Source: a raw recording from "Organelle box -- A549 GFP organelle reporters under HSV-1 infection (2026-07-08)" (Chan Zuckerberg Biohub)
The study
Live A549 human lung adenocarcinoma cells, each well carrying one GFP-tagged organelle marker, are left uninfected or infected with mCherry-tagged herpes simplex virus 1 (HSV-1) at MOI 3 and imaged every 3 h on a spinning-disk confocal.

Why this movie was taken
It is one of 18 uninfected control fields (wells A2, D2) for the TOMM20 marker, for comparison with 32 infected fields (wells B2, C2). No virus was added to this well. Four panels show one field. Top left: GFP-TOMM20, mitochondrial outer membrane. Top right: label-free phase, one plane. Bottom left: the virus's mCherry channel, which would fill infected cells, one plane. Bottom right: Hoechst (DNA), one plane. Seven frames, at 0, 3, 6, 9, 12, 15 and 18 h after virus was added to the infected wells; 0.351 µm per pixel. GFP is a maximum projection that may not span the cells' whole depth. Fluorescence is reduced in size and shown at gamma 0.7 with fixed contrast; the brightest parts can saturate. Bleaching, drift and focus are uncorrected. Cells can move, divide or detach unseen between frames. The field was not chosen for what it shows.

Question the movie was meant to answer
Without virus, how do the mitochondria, nuclei and cell layer look over 18 h, and does anything change?

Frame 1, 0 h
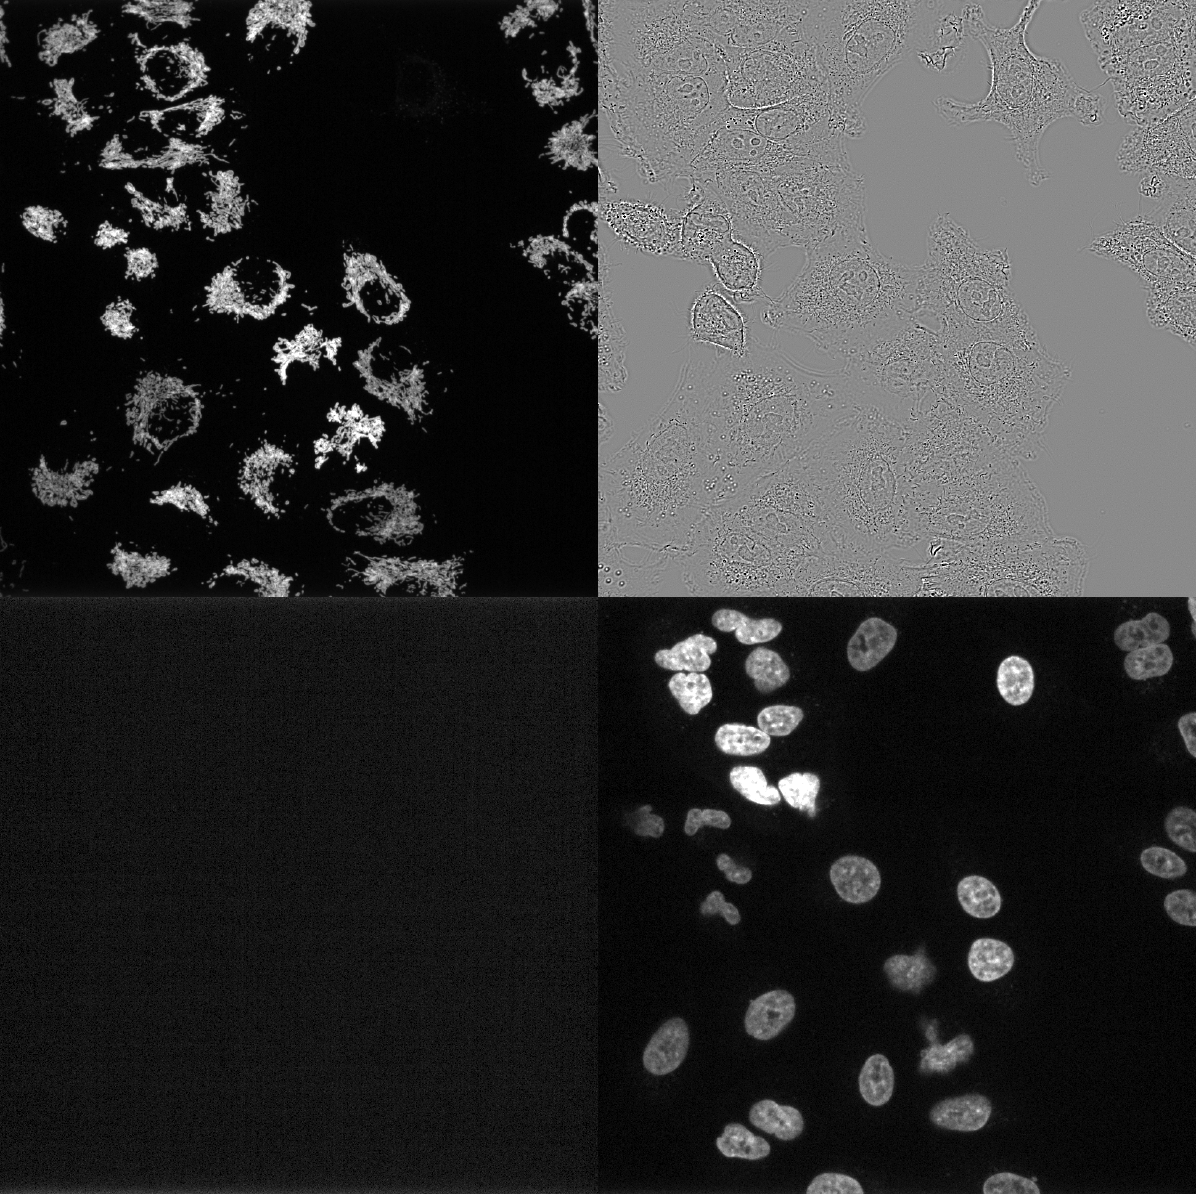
These A549 cells form a patchy epithelial sheet, and each cell's mitochondria are outlined by GFP-TOMM20, a receptor subunit of the outer-membrane complex that imports proteins made in the cytosol. Mitochondria normally move along microtubules while fusing and dividing, so their layout reflects cell shape, cell cycle and stress. HSV-1 is known to disturb mitochondria and nuclei; this well receives no virus, so it tests what 18 h of growth and imaging do alone.

At the start most cells look healthy: they are flat and spread, with oval nuclei and visible nucleoli. Their mitochondria are short rods and threads gathered around or to one side of the nucleus, with only scattered ones in the thin periphery. The mCherry channel shows no cell-shaped signal, as expected.

The population is not uniform. The isolated, branched cell at the gap has a clear nucleus but almost no GFP, so it probably expresses little of the marker rather than lacking mitochondria. Four small, thick cells on the left pack their mitochondria into compact balls beside small, lobed nuclei; they may be poorly spread, stressed or recently divided. Two cells in the central sheet have brighter, clumped mitochondria and ragged nuclei, a state whose cause one frame cannot settle.

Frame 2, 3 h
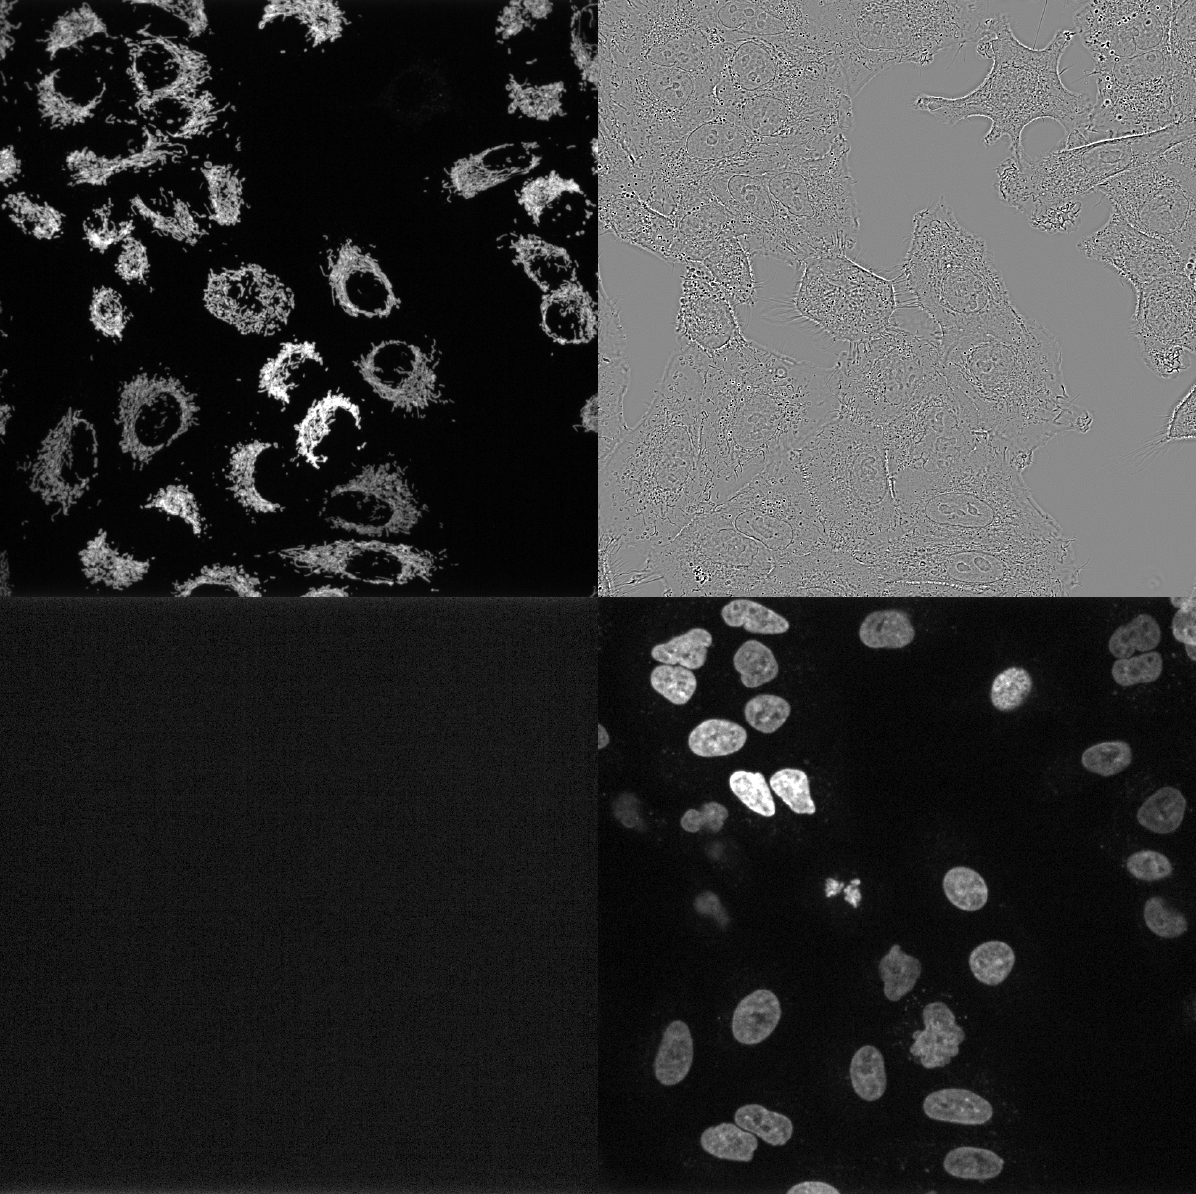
One cell in the central sheet has entered mitosis, so the uninfected layer is still cycling. Its oval interphase nucleus has been replaced by small, intensely Hoechst-stained chromosome clumps, while the cell margin has drawn in, leaving fine retraction fibres. Its mitochondria, gathered around the nucleus at 0 h, are now short pieces spread through the cell. In other mammalian cells, mitotic kinases activate the fission protein DRP1, and such scattering helps both daughters inherit mitochondria. One Hoechst plane cannot settle the exact stage.

The two brightly labelled cells have loosened their clumped mitochondria into perinuclear crescents, and their nuclei look less ragged, though still lobed. That recovery argues against progressive damage; they are probably sisters settling after division. The small, thick cells on the left have also opened out somewhat, which fits continued spreading. An elongated, GFP-positive cell now lies beside the branched cell, probably having migrated in from the right-hand group. The mCherry channel remains empty.

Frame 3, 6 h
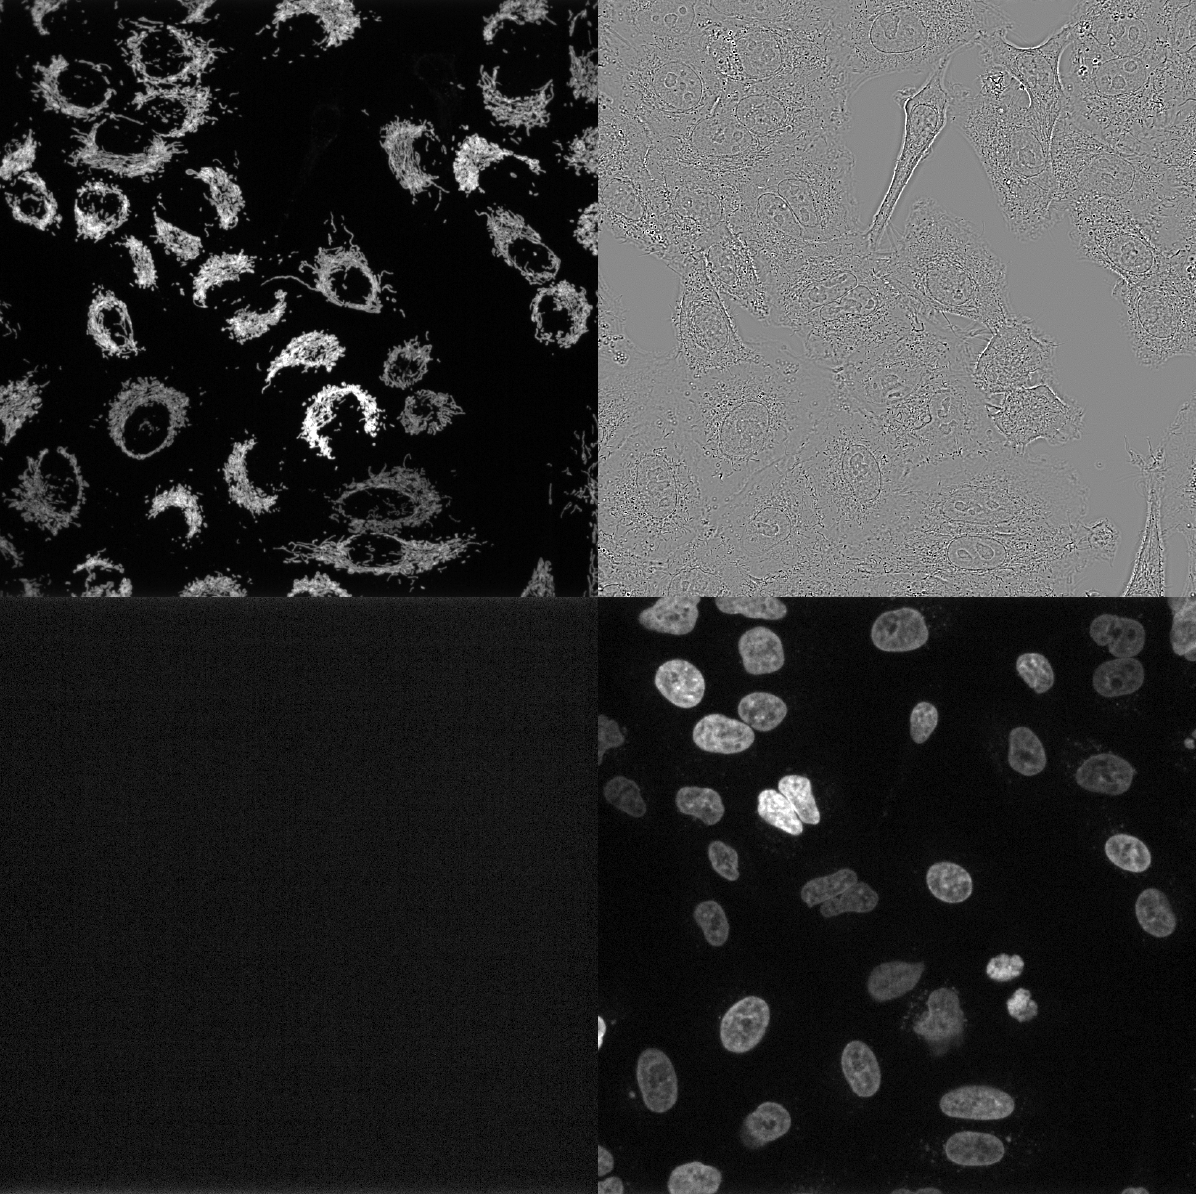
The uninfected layer is dividing freely. The cell in mitosis at 3 h is now two daughters with closely paired nuclei and a mitochondrial crescent flanking each, so the scattered mitochondria were shared out and then regathered. Its right-hand neighbour, in interphase at 3 h, has also divided: two compact cells with small, dense, irregular nuclei carry similar, modest GFP-TOMM20 signal, which suggests division ended recently.

The branched cell probably divided too, unseen: its single, speckled nucleus has given way to two smaller ones, in a spindle-shaped cell crossing the gap and a cell opposite. Both are nearly GFP-free, supporting low, inherited marker expression.

The compact cells on the left have opened out further, with mitochondria now around or beside better-defined nuclei. Of the two bright cells, one now has a smooth nucleus, but the other remains lobed, so my reading of recovering sisters holds only in part. mCherry stays empty.

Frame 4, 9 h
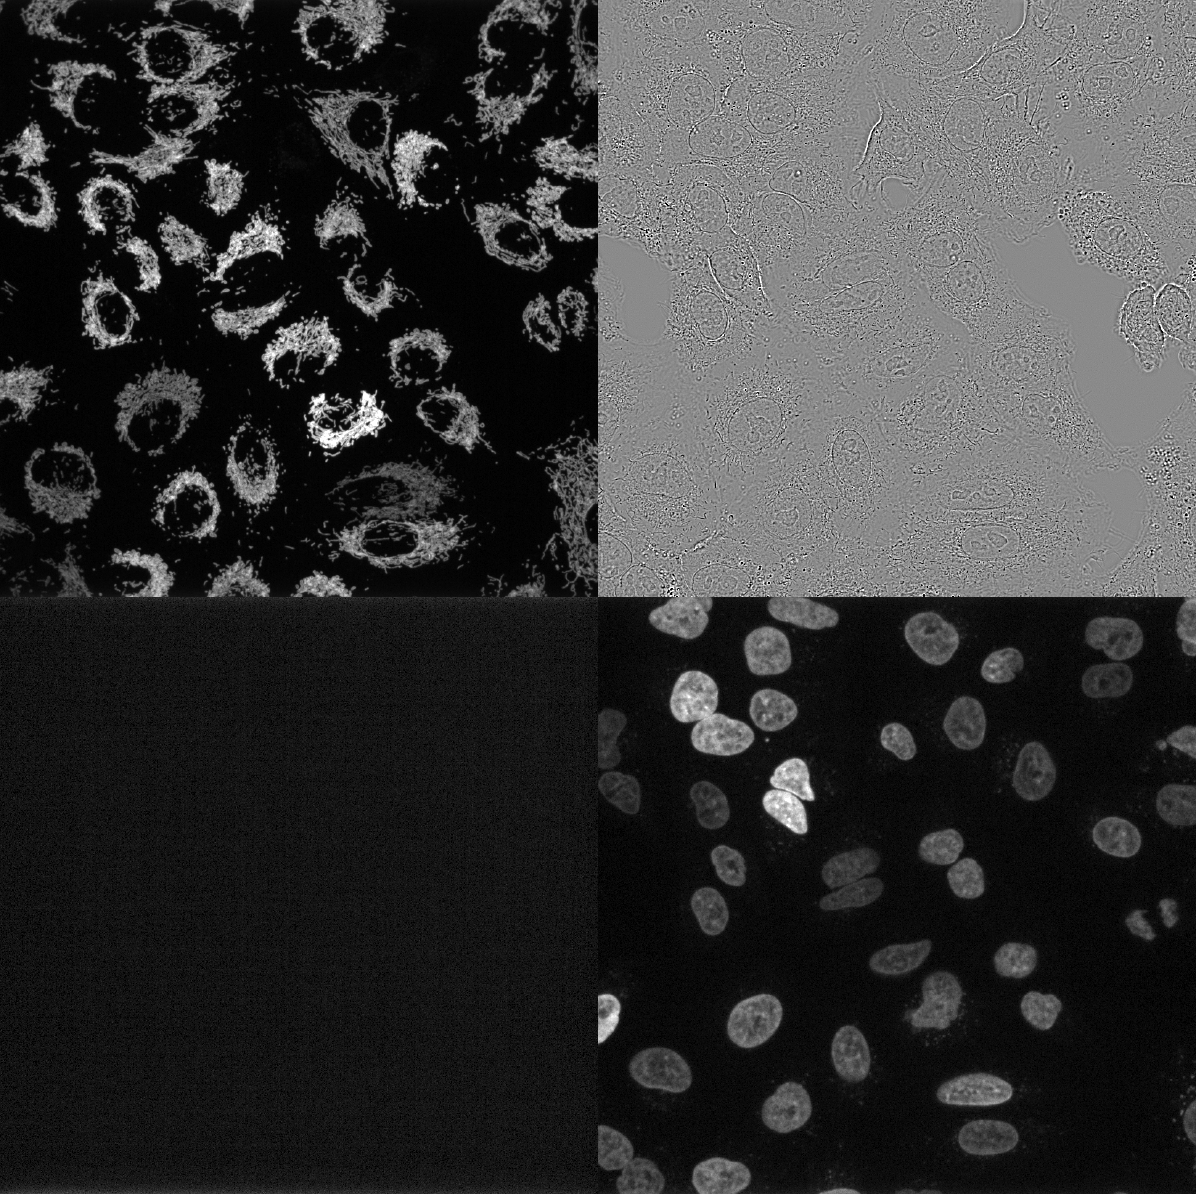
The layer is still dividing and is now closing its gap. At the right edge, a cell that was in interphase at 6 h is caught in late division: two rounded halves press together, each with a dense chromatin bar and its own share of mitochondria. The central cell with long mitochondrial threads has also divided, unseen; its daughters sit together, each with its mitochondria massed on the side away from the sister. The recent daughters to their right now have larger, smoother nuclei, consistent with chromatin decondensing, and their mitochondria have spread around the nuclei.

Two GFP-positive cells have moved toward the gap as the GFP-poor spindle cell widened, leaving only a small opening there. The leading cell's mitochondria form long, aligned threads, probably following microtubules as it stretches.

The brightest cell keeps its lobed nucleus while its mitochondria have shifted to the opposite side, so its abnormality persists without visible collapse. mCherry remains empty.

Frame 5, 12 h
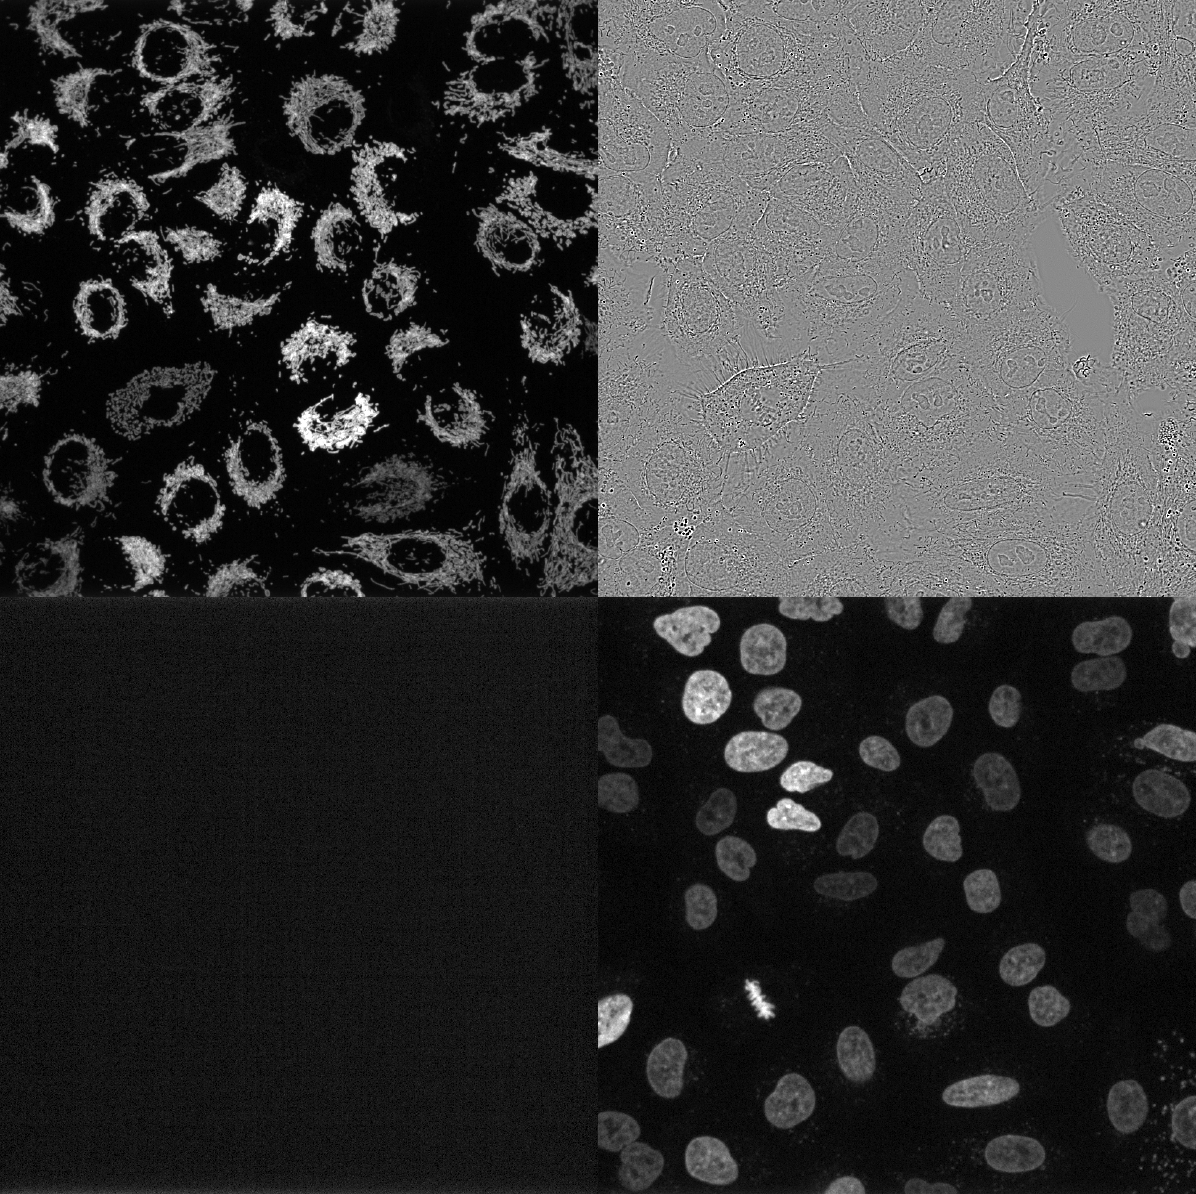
The uninfected layer is still dividing and has nearly sealed its gaps. The modestly labelled cell left of centre, in interphase at 9 h, is now in metaphase: its chromosomes form one dense plate seen edge-on, and its margin has drawn back, leaving retraction fibres. Its mitochondrial crescent has broken into short pieces spread through the cytoplasm but absent from the centre, where the spindle probably excludes them. This repeats the scattering seen at 3 h.

The small central opening has closed and the right-hand gap is now a narrow strip; bare substrate has fallen to about 1% of the field. An elongated cell, probably from beyond the lower edge, has filled the space below the strip. The formerly stretched leading cell has regathered its aligned threads into a ring around the nucleus, supporting a link between stretch and alignment.

The pair dividing at 9 h has flattened. Three touching nuclear lobes sit beside one mitochondrial crescent, so incomplete cytokinesis with lobed daughter nuclei is possible, as are two overlapping sisters. The brightest cell's nucleus is rounder, though still uneven. mCherry stays empty.

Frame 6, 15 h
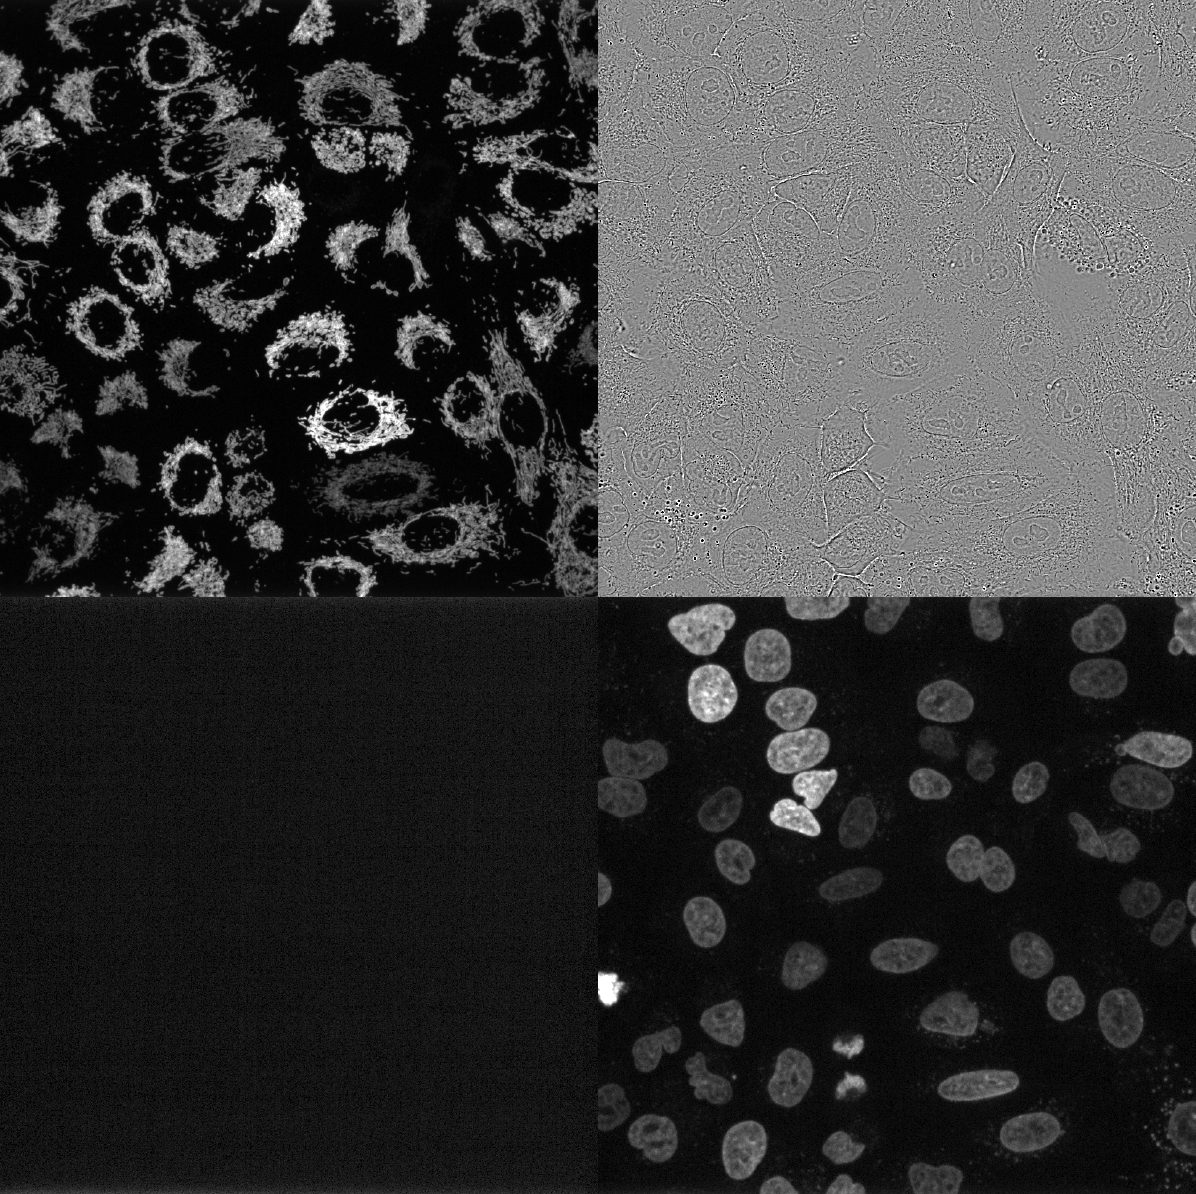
The uninfected layer is in its busiest spell of division so far. The 12 h metaphase cell has probably become two modestly labelled neighbours with separate nuclei, each with a regathered mitochondrial cluster beside it. Close by, a freshly divided pair still has small, dense chromatin masses, and mitochondria surround both, so each daughter inherited a share.

Three other interphase cells appear to have divided unseen: one at lower left, the brighter cell that had followed the leading cell into the upper gap, and a ringed cell beside the right-hand gap. Each is replaced by two smaller cells with small or lobed nuclei, probably still re-forming after mitosis. The former leading cell itself has not divided and keeps its mitochondrial ring. At the left edge, condensed DNA amid scattered short mitochondria suggests another mitosis.

The brightest cell's mitochondria now encircle a smoother nucleus, further evidence against progressive damage. The lobes questioned at 12 h are now two distinct nuclei, but whether they share one cell remains unclear. The last bare strip is now covered by a thin, smooth part of the sheet, probably a spread lamella, while the elongated cell below it has advanced about 30 µm, its mitochondria aligned along its length. mCherry stays empty.

